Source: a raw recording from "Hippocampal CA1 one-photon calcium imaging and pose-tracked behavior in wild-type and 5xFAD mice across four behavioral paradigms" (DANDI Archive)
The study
The authors recorded dorsal CA1 of freely moving wild-type and 5xFAD (Alzheimer's model) mice in three open-field paradigms and a contextual fear task, some with saline or MK-801, to ask how CA1 cells represent place, movement, objects and context.

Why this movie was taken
It is one of 201 sessions, not chosen for its content. Wild-type male mouse H33, 8 months old, is in a 44 x 44 cm arena with four fixed objects, day 3 of 4; no drug is mentioned. Virally expressed GCaMP6s brightens as calcium rises in active neurons. Left: fluorescence at fixed contrast. Right: local dF/F above each pixel's 30th percentile, diffuse background subtracted, black 0 to white +43.9%; field-wide changes show only on the left. The clip lasts 59.43 s, starting 501 s into the session; each of 178 frames averages 10 raw frames (about 0.34 s), so fast events are blurred. Pixels 2.53 µm; rigid motion correction; lossy compression. The behaviour camera is not shown. Scoring: speed about 0 cm/s and in a corner throughout; motionless 0.0-2.3, 6.9-8.3, 10.4-13.1, 38.6-40.5, 45.2-46.7, 47.0-48.3, 49.6-50.8, 52.6-53.8, 57.6-58.9 s.

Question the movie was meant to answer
Which CA1 cells change their calcium signal, when and where in the field, and does this relate to the animal's scored behaviour?

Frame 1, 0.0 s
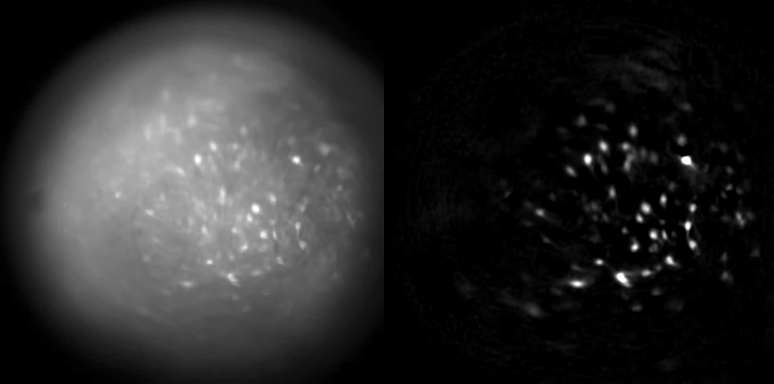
The tissue is dorsal CA1 of a wild-type mouse, where pyramidal cells lie packed in a thin layer, with inhibitory interneurons in and around it. CA3 and entorhinal inputs excite the pyramidal cells, and the interneurons limit which of them fire. Each burst of spikes opens voltage-gated calcium channels; GCaMP6s brightens within a few hundred milliseconds and then fades over a second or more as calcium is pumped out, so it gives a smeared record of recent firing. During movement, known CA1 ensembles code place through theta-paced firing; in immobility, many cells join brief sharp-wave ripple bursts. Here the mouse stays in a corner, so the movie can probe the resting state and small movements rather than place coding.

The clip opens during scored immobility with calcium already raised in many cells at once: several dozen somata stand above their own baseline, clustered in one part of the field, and a few bright ones show thin processes, probably proximal dendrites. The rest of the field is diffuse glow, probably out-of-focus neuropil or cells beyond the focal plane, so silence there cannot be assumed. This breadth suggests a recent shared burst whose calcium is still clearing, but one frame cannot exclude independent activity or bleaching that lifts early values.

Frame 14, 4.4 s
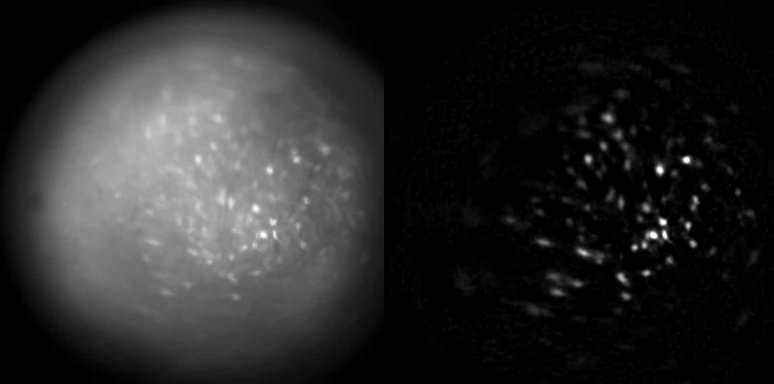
CA1 is now passing activity from one set of cells to another, rather than simply relaxing from a single burst. Cells bright at the start, including those along the lower margin of the active region, dim gradually over about 4 s. Others rise at different times: one soma in the central cluster by 0.7 s, close neighbours and several cells toward the lower left by about 3 s, and two more abruptly between 3.7 and 4.4 s. The fast rise and slow fall suggest brief spike bursts followed by calcium clearance and slow GCaMP6s unbinding; cells that stay bright throughout probably fired repeatedly. My earlier idea of one shared burst therefore explains only part of the opening activity.

Recruitment begins during scored immobility and continues after it ends at 2.3 s. The diffuse glow follows the behaviour more closely: it sinks by about 3% through the still period and returns within a second, between 2.7 and 3.4 s. Out-of-focus cells and neuropil may quieten while the mouse is motionless and resume with small movements, but blood flow, focus or light level could also change this glow. The individual rises could reflect successive small ripple-associated ensembles, independent bursting or small movements; calcium imaging at this frame rate cannot separate them.

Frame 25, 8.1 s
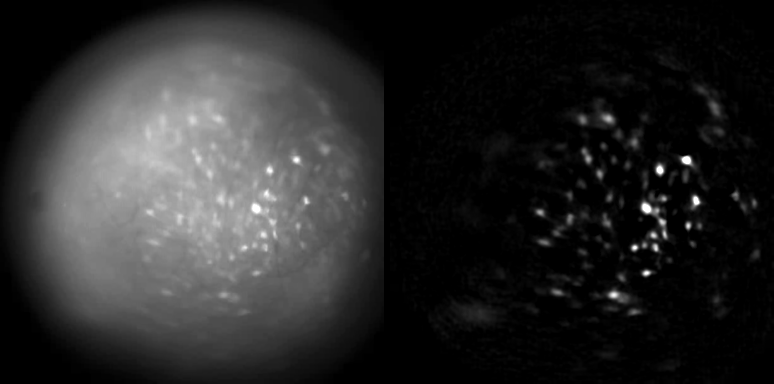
CA1 keeps turning over its active set, and some cells fire again while their earlier calcium is still clearing. Many cells toward the lower left, and the close group near the centre that was bright at 4.4 s, fade over the next 2-4 s. One soma at the right of that group rises by 5.0 s. Between 6.0 and 6.7 s three separated cells brighten together: one below the group, one to its right, and one above that had been dimming and so probably fired a second burst. The bright cell at the upper right regains its signal by 7.4-8.1 s, and a central soma climbs to become among the brightest at 8.1 s, as does one near the lower margin.

The three-cell rise starts just before immobility is scored at 6.9 s, while the later ones fall mostly within it, so stopping cannot have triggered them all. As stillness begins, the whole field brightens by 3.6% within one frame at 7.1 s, then fades over about 1.3 s. The step is similar from centre to dim rim, so it may reflect light level or a brief movement as easily as a shared burst in neuropil. Shared input, perhaps a ripple, could align the scattered cells, but so could chance.

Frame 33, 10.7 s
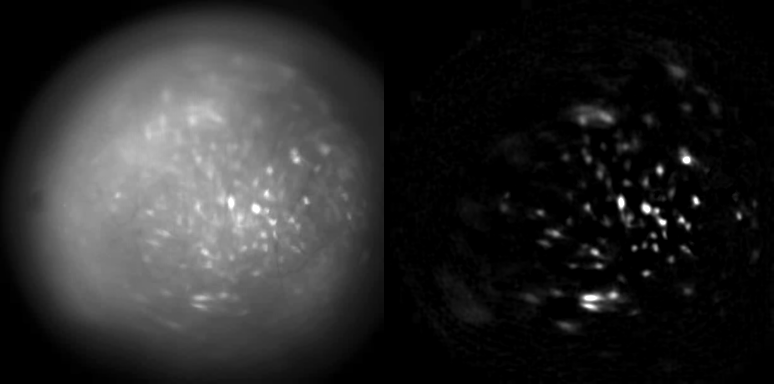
CA1 recruits new cells in at least two places while several earlier ones wind down, so turnover continues across a brief break in scored immobility (8.3-10.4 s). Two parallel, elongated sources near the lower margin rise together from 9.1 to 9.4 s and brighten through 10.4 s. They may be adjacent cells sharing input, or parts of one cell; the stretched shape may be optical, since many nearby cells share it. A soma left of the brightest central cell rises between 9.7 and 10.4 s and is stronger by 10.7 s, with a thin process trailing below it, probably a dendrite. Smaller rises appear right of the central group by 9.4 s and toward the lower left by 10.4 s.

The cells above and below the group that joined the earlier three-cell event fade, while the brightest central soma stays high, suggesting continued firing. The pair starts outside scored immobility and the new soma close to its return, so no single behavioural transition explains both. The broadening upper patch is probably out-of-focus activity.

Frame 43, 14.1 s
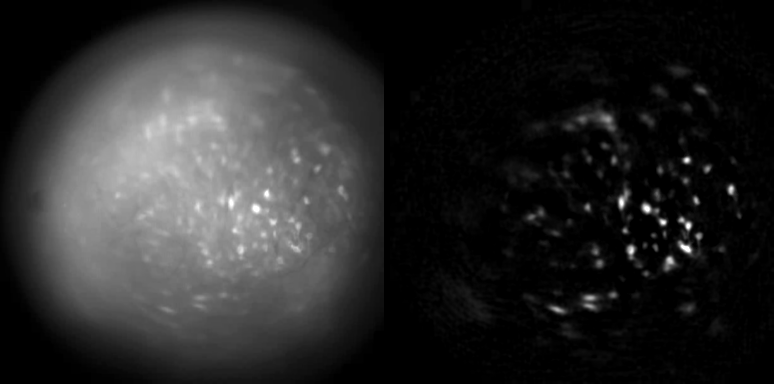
CA1 shifts from scattered recruitment during scored immobility, through a short pause, to a tight local burst just after stillness ends. Within the still period, a small source at the lower end of the process beneath the left central soma brightens by 11.4 s, as does a cell beside the bright upper-right one. By 12.4 s a soma further below the centre, a cell near the right margin and an elongated source beside the lower parallel pair have also risen. Recruitment then nearly stops from about 12.8 to 13.4 s, and the diffuse glow drifts down by about 2% over the still period, so both visible and out-of-focus cells may have quietened. The pair and the upper-right cell fade gradually as calcium clears. The process I called a dendrite may instead belong partly to the newly lit lower source.

Between 13.4 and 14.1 s, several neighbours at the lower right of the active region brighten together, some with fuzzy surrounds that may be processes or out-of-focus cells. Shared input or a ripple could align them, but optical mixing between neighbours may exaggerate their synchrony. They rise after immobility ends at 13.1 s, possibly linked to a small movement, though one coincidence cannot show that.

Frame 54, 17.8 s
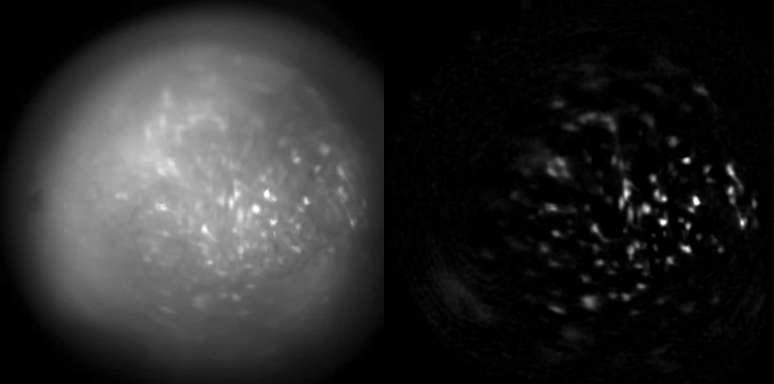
CA1's local burst at the lower right winds down over 3-4 s, as expected if those cells fired once and are clearing calcium, while activity moves to other parts of the field. By 14.8 s a soma touching the left central one brightens, as does the cell just below and right of the brightest central soma. Another above the centre joins at 15.4 s. By 16.1 s several cells on the left of the active region have risen, and a cell to the right of centre climbs through 17.1 s.

Near the right margin, long thin sources appear from 16.1 s, and by 17.8 s they include a bright spot at the lower end, probably a soma with its dendrites or neighbouring cells in line. The long-active central soma finally dims. The lower parallel pair gives way to one rounder source, probably a different, less focused cell.

No scored immobility falls in this interval, yet recruitment continues, so turnover does not depend on the motionless state.

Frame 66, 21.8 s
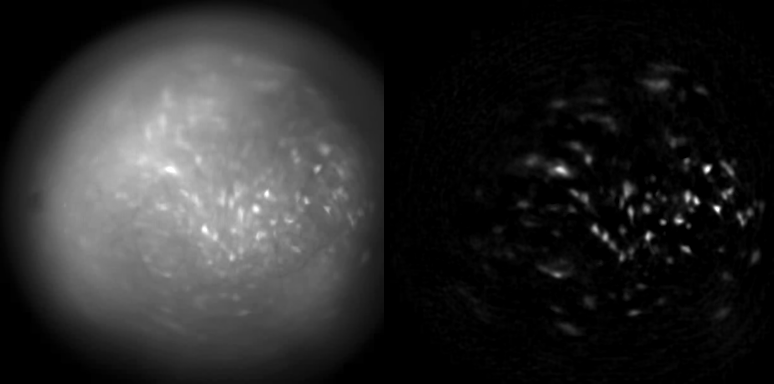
CA1 moves from staggered, single-cell recruitment to a near-simultaneous rise in scattered cells. A broad source at the upper left of the active region climbs from 18.5 to 20.5 s and then declines slightly; its blurred, stretched form suggests a cell, or several, outside best focus. A soma near the upper right rises through 19.8 s and stays bright, probably through repeated firing, while the bright cell right of centre and the one below the central group dim slowly.

Between 20.5 and 21.2 s, a short chain of somata below the centre, another just to its right, two cells at right of centre and fainter ones on the left brighten together. Their separation makes optical mixing an unlikely sole cause, so shared excitation or brief release from inhibition is plausible. A ripple remains possible, because the mouse is nearly stationary even without scored immobility, but small movements, chance or a slight focus shift could also contribute. Persisting neighbours argue against focus alone.

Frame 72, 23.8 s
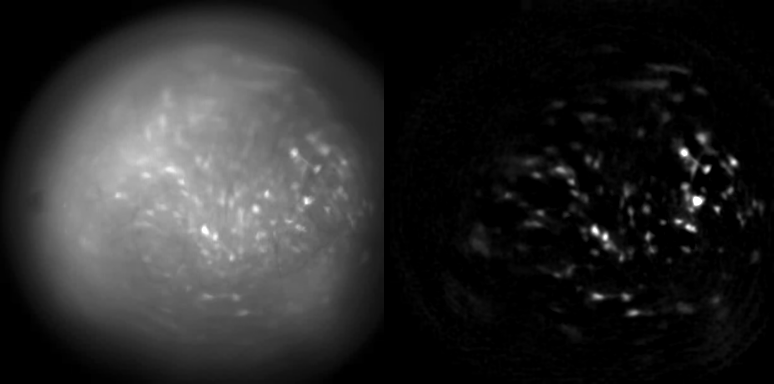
CA1 follows the near-simultaneous rise with staggered, local recruitment, in which cells beside already active ones join one after another. A soma right of centre climbs from 22.2 to 22.8 s and brightens again by 23.5 s, so it probably keeps firing. The upper cell of the chain below the centre strengthens by 22.5-22.8 s, and its immediate neighbour follows by 23.5 s. Below the right-of-centre cell, another soma rises at 23.2-23.5 s as its bright neighbour fades. Near the upper right, a soma brightens steeply from 23.2 to 23.8 s, with thin processes nearby, probably dendrites.

Near the lower margin, one source appears by 22.8 s and a second, joined to it by a thin line, by 23.2-23.5 s. Back-propagating spikes cross dendrites in milliseconds, so this lag suggests two cells rather than one, although a focus shift could reveal them successively. The broad upper-left source fades meanwhile.

The diffuse glow swells too, peaking near 22.2 s at about 3% above its 21.2 s level and falling back by 23.8 s. It rises more at the right edge than at the top, which suits out-of-focus cells or neuropil better than a uniform light change, although blood flow or focus could contribute. No immobility is scored here, so no scored transition explains these rises.

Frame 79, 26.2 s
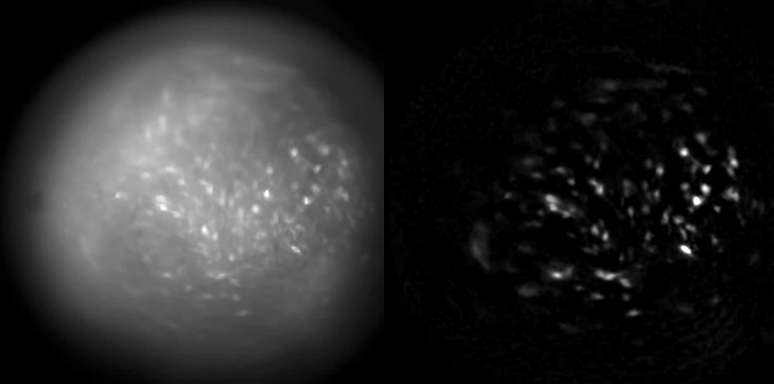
CA1 pauses in recruiting cells for about 1 s, then brings a new, widespread set into activity. From 23.8 to 24.8 s the chain below the centre and most other active cells only dim, consistent with calcium clearance outpacing new firing. Between 24.8 and 25.5 s a soma toward the lower left, several at the lower right and a pair above the central chain rise. By 25.9 s the brightest lower-right soma strengthens and elongated, touching sources light below the centre. A left-side cluster and a cell beside the bright right-of-centre soma climb through 26.2 s, while that soma finally fades.

This spread over roughly 1 s is too long for one ripple, which lasts about a tenth of a second, but several in a row, or a slower wave of shared excitation, could produce it. A blurred patch at the left edge brightens too, so slight tissue movement may contribute. No immobility is scored here, though a small unscored movement is possible.

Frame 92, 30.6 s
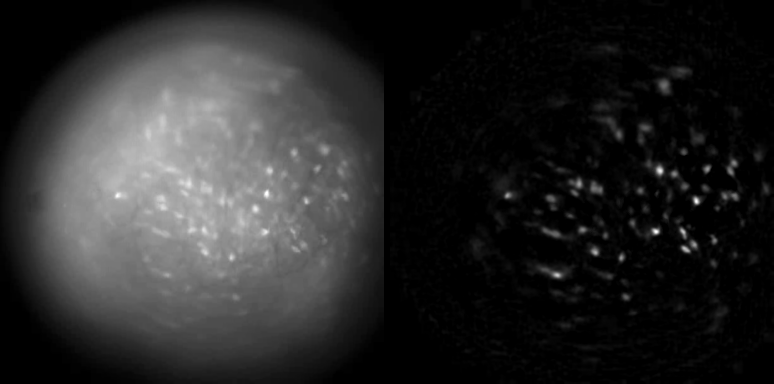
CA1 lets the widespread set that rose by 26.2 s wind down while smaller groups take over in sequence. The bright lower-right soma, the upper-right soma and the sources below the centre dim over about 4 s, which fits calcium clearance with little new firing; the bright right-of-centre cell fades least, so it probably keeps bursting.

Cells near the right margin peak first, at 26.9-27.5 s, with a thin process visible, probably a dendrite. A soma below the centre climbs from 27.5 to 28.2 s. By 29.2 s a small cluster left of centre, a far-left soma and two cells below and right of centre have joined. One of these peaks at 29.9 s with a curved process beside it, perhaps its dendrite. By 30.6 s a soma above the centre and an elongated left-side source have risen.

These steps are seconds apart, so a single ripple cannot explain them; successive ensembles or independent bursts could. Recruitment again proceeds without scored immobility.

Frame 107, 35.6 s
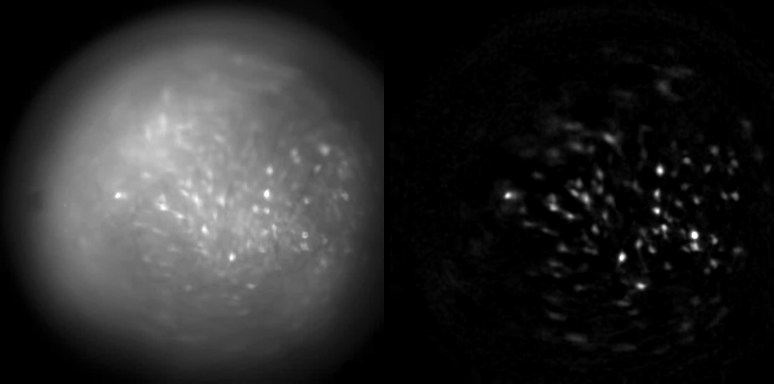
CA1 shifts from strong firing in two widely separated cells to brief, near-simultaneous recruitment on the right of the active region. The soma above the centre that had joined by 30.6 s and the far-left soma both brighten strongly by 31.6 s, then fade only slowly, so they probably burst hard or repeatedly. The earlier bright right-of-centre cell is different and keeps dimming. A diffuse halo rises with the far-left cell, probably its scattered light or out-of-focus processes. A curved source leading down toward the soma above the centre brightens too, perhaps its dendrite, although a blurred neighbour is possible.

As the elongated lower-left source fades, a central soma climbs from 32.2 to 33.9 s, joined by cells on the left and a pair of left-side sources. Another source above the centre strengthens by 34.9 s. Between 34.9 and 35.6 s, a right-side soma and its close neighbour, two cells below the centre and one beneath the bright soma above the centre rise abruptly. Their spacing favours shared input over optical mixing, but a ripple, an unscored movement or chance could align them. No immobility is scored here.

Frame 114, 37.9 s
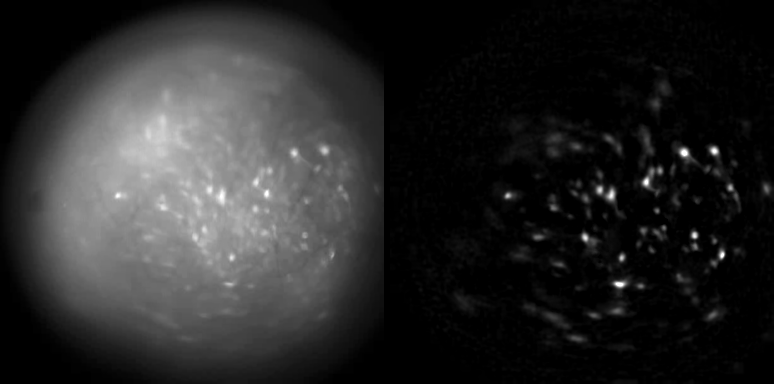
CA1 makes another abrupt change of active set, and this one starts before the next scored immobility at 38.6 s. Through 36.3 s most cells only dim, apart from an upper-right soma that begins rising by 35.9 s. Between 36.3 and 36.9 s, two adjoining central somata, one below and left of them, one near the lower margin beside a fading cell, and one at the lower right brighten together. A tapering process trails from the central pair, probably a dendrite filling with calcium during strong firing.

Recruitment then turns local: from 37.3 to 37.9 s a second upper-right soma climbs steeply and shows its own thin process, while a cell right of centre brightens below two fainter neighbours. The wide spacing of the first rise suggests shared excitation, possibly ripple-related. Blurred streaks along the lower margin brighten with it, though, so a slight tissue or focus shift, perhaps from a small unscored movement, may contribute.

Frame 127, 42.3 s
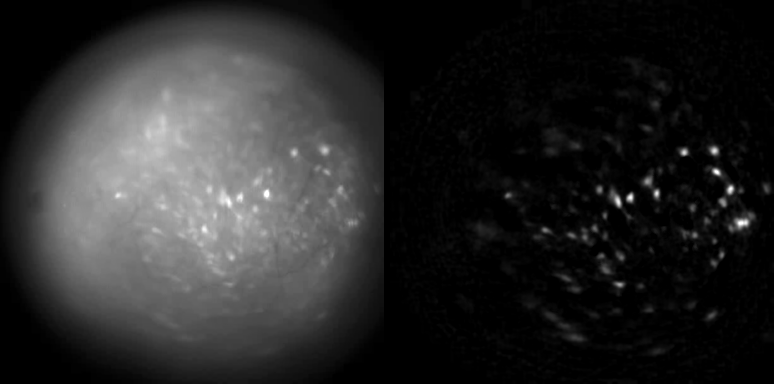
CA1 adds a few more cells around the start of scored immobility, falls almost silent for new recruitment as it ends at 40.5 s, then lights a scattered set. An elongated soma below the upper-right pair brightens between 37.9 and 38.6 s, mostly before stillness, as the right-of-centre cell peaks. The thin process from one of that pair reaches toward this new soma, but the overlap does not show a connection. Within stillness, by 39.3-40.3 s, a soma between the centre and right-of-centre cell climbs, as does the latter's lower neighbour. Meanwhile, cells at the lower right and lower margin dim. New rises are rare by 40.0-40.6 s, and the diffuse glow sinks by about 2.4%.

Between 41.0 and 41.6 s, a compact group at the right margin, a diffuse patch below the centre, small left-side sources and an elongated central source with a trailing process rise together, while the glow recovers. The central source sits slightly offset from the earlier pair, so it is probably an adjoining cell. Renewed shared excitation is plausible, but an unscored movement or focus shift could add to the blurred signals. By 42.3 s the patch fades while another right-side soma strengthens, which argues against focus alone.

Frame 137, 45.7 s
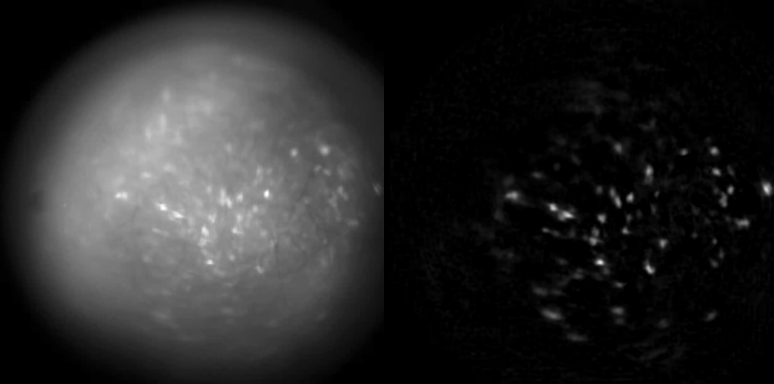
CA1 hands activity from the right side to the left and lower-central cells, mostly before immobility is scored at 45.2 s. The right-margin group dims over about 3 s, consistent with calcium clearance, although a soma beside it still rises by 43.0 s. Left of centre, one source brightens by 43.0-43.3 s and its upper-left neighbour joins by 44.0 s. This lag suggests two cells rather than one cell and its dendrite.

Between 43.3 and 44.0 s, a soma well below the centre rises abruptly with another just below the central group, blurred lower-margin sources and a cell at the far right edge. Such spacing favours shared excitation, possibly ripple-related, though a small unscored movement or focus shift could contribute to the blurred signals.

Recruitment then becomes staggered: a curved source at the lower right appears by 44.7 s and strengthens through 45.7 s, perhaps a soma with its dendrite. The far-left soma climbs too, and two more sources, above and below right of centre, appear by 45.7 s, after stillness begins. Stopping therefore cannot explain the main handover.

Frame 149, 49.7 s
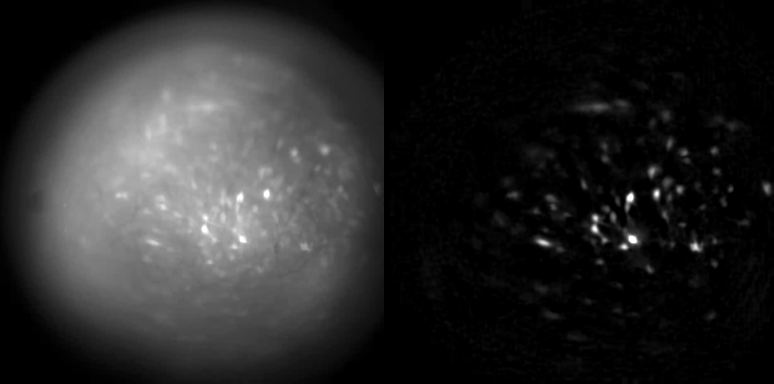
CA1 goes quiet during scored immobility, then recruits in two steps that end in a strong burst below the centre. From 45.7 to 47.0 s the left-side, lower-central and curved lower-right sources mostly dim as calcium clears with little new firing, so stillness alone does not drive recruitment.

In the next still period (47.0-48.3 s), a soma above the centre regains signal by 47.7 s, joined by another to its right. An elongated lower-left source and a central soma then climb to a peak by 48.3-49.0 s. The central cell's tapering process lights up with it, probably a dendrite filling with calcium during repeated spikes.

Between 49.0 and 49.7 s, a soma below the centre jumps from a faint signal, with a close neighbour, a left-hand pair and a lower-right cell bearing short processes. Most of this rise precedes immobility at 49.6 s. Shared excitation, perhaps ripple-related, fits the spacing, while the halo around the brightest soma is probably scattered light or nearby processes.

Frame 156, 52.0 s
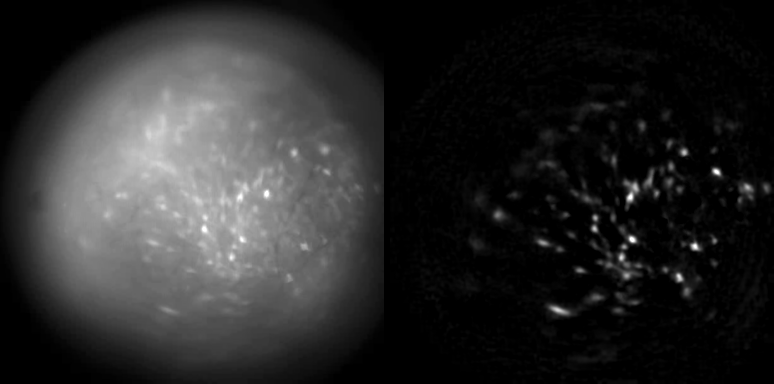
CA1 builds from the strong burst below the centre into a much broader recruitment, in two steps. Within scored immobility, between 50.0 and 50.4 s, a forked, fuzzy group just above the central soma rises with a soma near the right margin, which climbs further by 51.0 s, and a blurred source near the lower margin. The fork probably combines adjoining cells and their dendrites. The burst soma below the centre meanwhile dims gradually, as expected if its firing slowed and calcium is clearing.

After stillness ends at 50.8 s, faint sources multiply on the left by 51.0-51.4 s. From 51.4 to 52.0 s a dense group below the burst soma, a lower-right pair, a right-margin cluster, an elongated lower-margin source and the far-left soma brighten together, over about 0.7 s. More sources join here than in any earlier step, and the diffuse glow gains about 2.5%, so shared excitation reaching cells beyond best focus is likelier than coincidence. It could come from several ripples or from arousal with an unscored movement. Many late signals are blurred and peripheral, so a focus shift may add to them, although established cells largely persist.

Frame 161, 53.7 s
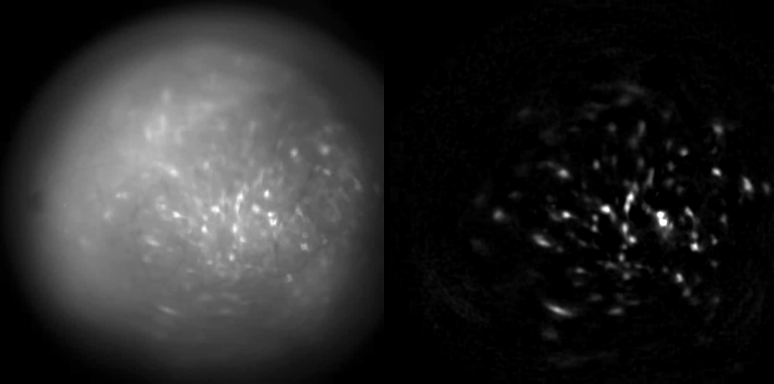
CA1 concentrates its firing into a strong local burst right of centre while the preceding broad recruitment winds down. A small source there appears by 52.4 s and an upper neighbour by 52.7 s. The neighbour then brightens steeply by 53.1 s, and another soma touching it joins by 53.4 s; both are near display maximum by 53.7 s. This stepwise order suggests adjoining cells firing in succession, probably repeatedly, with the fuzzy surround being scattered light or nearby processes.

Elsewhere, an upper-left soma and a blurred upper-right source rise by 52.7 s, and cells left of and below the centre strengthen through 53.4-53.7 s. A curved source and a thin process light up above the lower-right soma between 52.4 and 52.7 s, and that soma, which had been fading, brightens again by 52.7 s. They could therefore be its dendrite filling with calcium during renewed firing. The curved source starts about 0.3 s earlier, though, so a separate overlapping cell remains possible. The dense group below the centre fades.

The first rises precede stillness at 52.6 s, but most of the burst falls within it, so shared ripple-related excitation is possible but unproven.

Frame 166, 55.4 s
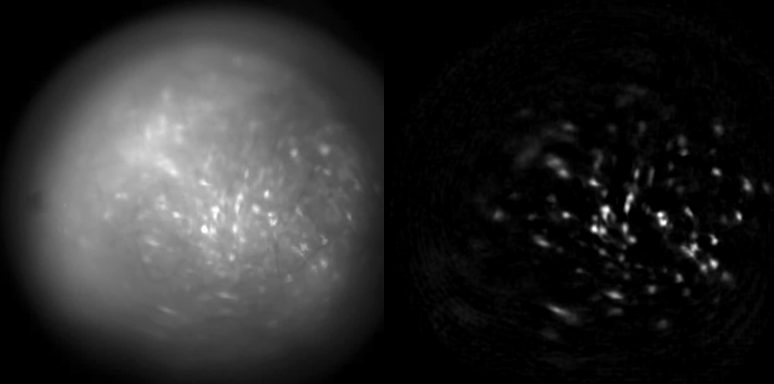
CA1 pauses for about 0.7 s after the right-of-centre burst, then brings in a broad new set about 1 s after immobility ends at 53.8 s. Through 54.4 s most cells only dim; the two touching burst somata fade slowly, as expected if their firing slowed while GCaMP6s still held calcium.

By 54.7 s a pair left of centre, a source above it and a diffuse upper-left patch begin to rise. Between 54.7 and 55.1 s the left-of-centre pair strengthens steeply, as a soma above it and a separate cluster at the lower right join. By 55.4 s the lower-right cluster shows a fuzzy, branched form, probably adjoining somata with processes, and a new source has climbed near the lower margin.

This spacing favours shared excitation, perhaps several ripples or an unscored movement. The upper-left glow also rises in the fluorescence view, probably neuropil or out-of-focus cells receiving the same drive, though a focus shift could contribute.

